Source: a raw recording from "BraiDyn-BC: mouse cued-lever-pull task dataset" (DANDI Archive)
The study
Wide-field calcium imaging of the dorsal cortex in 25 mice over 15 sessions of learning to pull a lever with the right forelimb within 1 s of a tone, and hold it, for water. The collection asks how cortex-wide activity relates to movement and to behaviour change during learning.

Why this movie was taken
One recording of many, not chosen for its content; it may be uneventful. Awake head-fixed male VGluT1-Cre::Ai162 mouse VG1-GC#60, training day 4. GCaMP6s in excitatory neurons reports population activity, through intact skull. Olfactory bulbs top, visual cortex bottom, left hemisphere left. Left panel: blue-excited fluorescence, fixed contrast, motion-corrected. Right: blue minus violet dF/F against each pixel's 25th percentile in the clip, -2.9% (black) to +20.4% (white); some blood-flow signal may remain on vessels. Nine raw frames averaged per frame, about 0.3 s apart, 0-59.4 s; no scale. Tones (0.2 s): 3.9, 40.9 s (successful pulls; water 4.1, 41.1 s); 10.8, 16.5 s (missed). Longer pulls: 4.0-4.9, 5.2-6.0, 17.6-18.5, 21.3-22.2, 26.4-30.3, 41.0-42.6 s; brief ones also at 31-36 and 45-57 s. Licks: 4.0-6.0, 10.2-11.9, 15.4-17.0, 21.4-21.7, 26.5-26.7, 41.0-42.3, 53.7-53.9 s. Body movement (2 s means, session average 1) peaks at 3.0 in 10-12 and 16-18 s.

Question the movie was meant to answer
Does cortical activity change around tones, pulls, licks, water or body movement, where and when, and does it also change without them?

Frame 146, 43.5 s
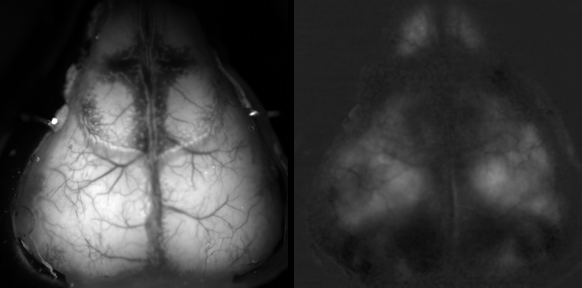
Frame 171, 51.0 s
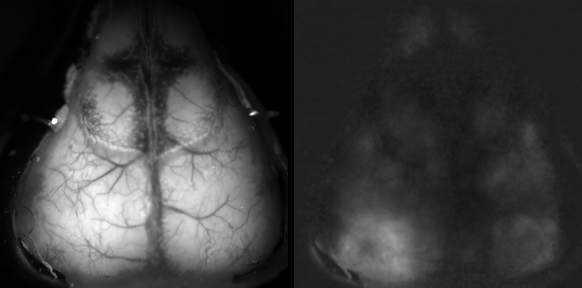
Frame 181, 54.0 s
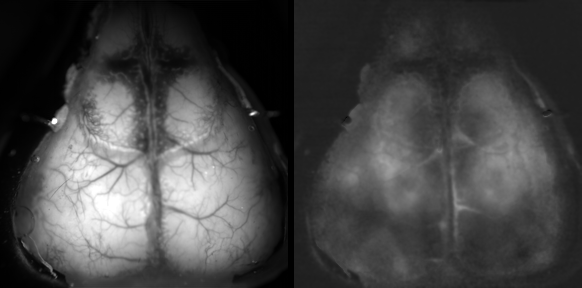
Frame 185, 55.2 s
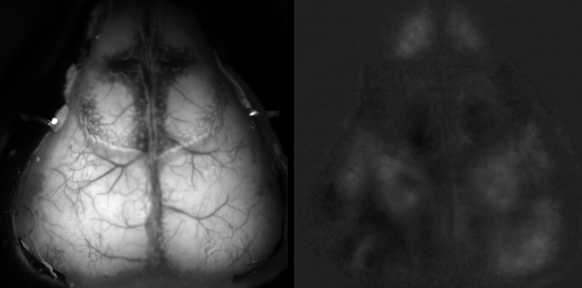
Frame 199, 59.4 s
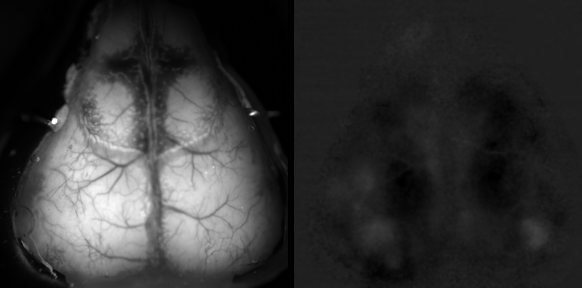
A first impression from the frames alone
Frontal and visual cortex activate together while the somatosensory cortex between them is suppressed. Seen: at 52.5 s paired oblique frontal bands and both visual areas are active while somatosensory cortex lies below baseline; a weaker version with midline strips and olfactory bulbs recurs at 57.6 s and into the following second. Only the first occurrence precedes a pull and licks. The two poles are not contiguous, so a travelling wave confined to neighbouring tissue is a poor account. Inference: a distributed rest-state network, eye or face movement, or internal drive could couple them.

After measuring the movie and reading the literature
Frontal and visual cortex overlap while S1 rests
In a still mouse the front and back of the cortex sometimes light up together while the body-sensing area between them is dark; here the link between front and back is weak or absent, and the dark middle is no lower than at other quiet moments.

The tests that would settle this, full sessions with pupil, eye and face signals, could not be run. What follows rests on six one-minute clips from four mice.

When this mouse sits still, two parts of its cortex flicker: a pair of oblique anterolateral frontal bands, and the visual areas. In both named episodes (2 of 2; 51.3-53.4 s and 57.6-58.5 s) both brighten while the forelimb/trunk somatosensory cortex between them is dark. That is real: bilateral, lasting several frames, without measurable motion in sampled frames, and with frontal and visual rises in blue fluorescence alone.

'Suppressed' does not hold. S1 follows body movement (r = 0.73), zero is the 25th percentile of an active minute, and S1 is no lower with both poles active (-1.43%) than with neither (-1.53%). Blue-only values differ slightly the other way (-0.82 versus -0.54%). In the second episode most of the drop comes from the violet correction, and many pixels are clipped at the display floor.

'Activate together' is at best weak. In the first episode the frontal signal is a plateau while visual cortex pulses twice and drops (r = -0.31). Of ten visual bouts with low S1, three have little or no frontal signal. Low-S1 frontal-visual correlation passes p<0.05 in 0 of 6 clips; the test recovers injected coupling of r about 0.5 in 32 of 32 trials, but of r about 0.3 in only 18 of 32. So moderate coupling is unlikely in this clip and weak coupling would be missed.

Several results point the other way. All five frontal bouts at low S1 had visual activity nearby, though shifted data give 82% (p = 0.33; 63%, p = 0.08, under a wider shift). Pooled over this mouse's three clips, joint frames number 48 against 38 (p = 0.018-0.027, uncorrected); the other three mice show none (39 against 38). Episode two rises together (r = 0.72), and two other clips show fast quiet co-variation. I therefore give weak coupling about 25%.

At least one frame of the pattern appears in 3 of 5 other movies, covering 2 of 4 mice. The first plateau precedes a pull and licks, but pre-pull frontal activity was present in only 2 of 9 pulls here and 1 of 10 on day 1, and similar bands occur without pulls. Cause and mechanism are untested.

The data paper, in the passages read, describes pull-aligned activity, not this state. The nearest paper I opened, PMC10592480, already reports bilateral anterolateral frontal fluctuations at rest, desynchronised from posterior cortex. What is left is a momentary overlap and a hint of weak coupling in one mouse.

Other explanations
A. Frontal-visual coupling at rest, weak and perhaps specific to this mouse: about 25%. For: pooled p = 0.018-0.027, event 2, fast co-variation in two clips. Against: no excess in the other three mice, 0 of 6 single clips, and mostly visual bouts too common to be informative. A strong network with active S1 suppression: about 5%; S1 has no extra depth in corrected data (blue-only 0.3% lower).
B. Event 1 frontal plateau is pull/lick preparation: about 20%, compatible with the above. For: frontal rises 2.3 s before the pull at 53.6 s; on day 1 rises precede pulls at 53.1 and 58.1 s. Against: a pre-pull frontal level above 2% in only 2 of 9 pulls here (one of them, 17.6 s, during ongoing movement) and 1 of 10 on day 1 (58.1 s is 1.7%); event 2 has no later pull in the clip; bands occur in the no-pull resting movie.
C. Eye or face movement drives both poles: about 10%, untested; no eye or face signal here.
D. Blood-flow or correction artefact for the two poles: below 3%. For the S1 negativity in event 2: substantial contribution.
E. Baseline choice: zero is each pixel's 25th percentile in an active minute, so about a quarter of frames lie below zero by construction. Contributes certainly.

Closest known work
Nearest, opened: PMC10592480 (passages). Awake spontaneously behaving mice: at rest, lower arousal brings larger fluctuations 'predominantly in the anterior lateral frontal cortex', which becomes more bilaterally symmetric and less synchronised with posterior cortex; resting activity is strongest in anterior lateral frontal, lateral somatosensory and visual cortices. Same: bilateral frontal bouts and visual fluctuations at rest, weak frontal-posterior coupling. Differs: running wheel rather than lever task; correlation and variance measures. Left as new: only the momentary frontal-plus-visual picture with low S1, in 2 of 4 mice, and an untested hint of weak coupling in one mouse.
PMC8285666 (passages opened): ALM delay activity with brief orofacial suppression before licking; bears on rival B; cued, trained task and another suppressed area.
PMC6510533 (passages opened): ongoing activity mostly bilateral, less so in monocular V1 and, during task engagement, M2.
PMC5883328 (not opened, abstract excerpt): arousal effects depend on sensory modality.

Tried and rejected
Motion (ten frames sampled), duplicate frames, background drift: not the cause. Violet subtraction as source of the poles: rejected; as contributor to S1 negativity in event 2: kept. Whole-clip correlation as evidence: confounded by shared movement-related activity; global-signal regression gives -0.22 but can itself create negative values, so carries little weight. ROI placement: quiet r 0.06-0.21 over 15 combinations. Template matching: second template matches visual activity alone, not used. My first wording, that the overlap is chance, was too strong and is withdrawn: checks show low power for weak coupling and a pooled same-mouse excess. ROIs were hand-placed; other mice used shifted ROIs, not an atlas.
Data handling: each frame averages nine raw frames (0.3 s), so fast lags are invisible; the one-minute excerpt limits power; 8-bit clipping hides S1 depth. None can create the bilateral frontal and visual rises seen in the blue panel.

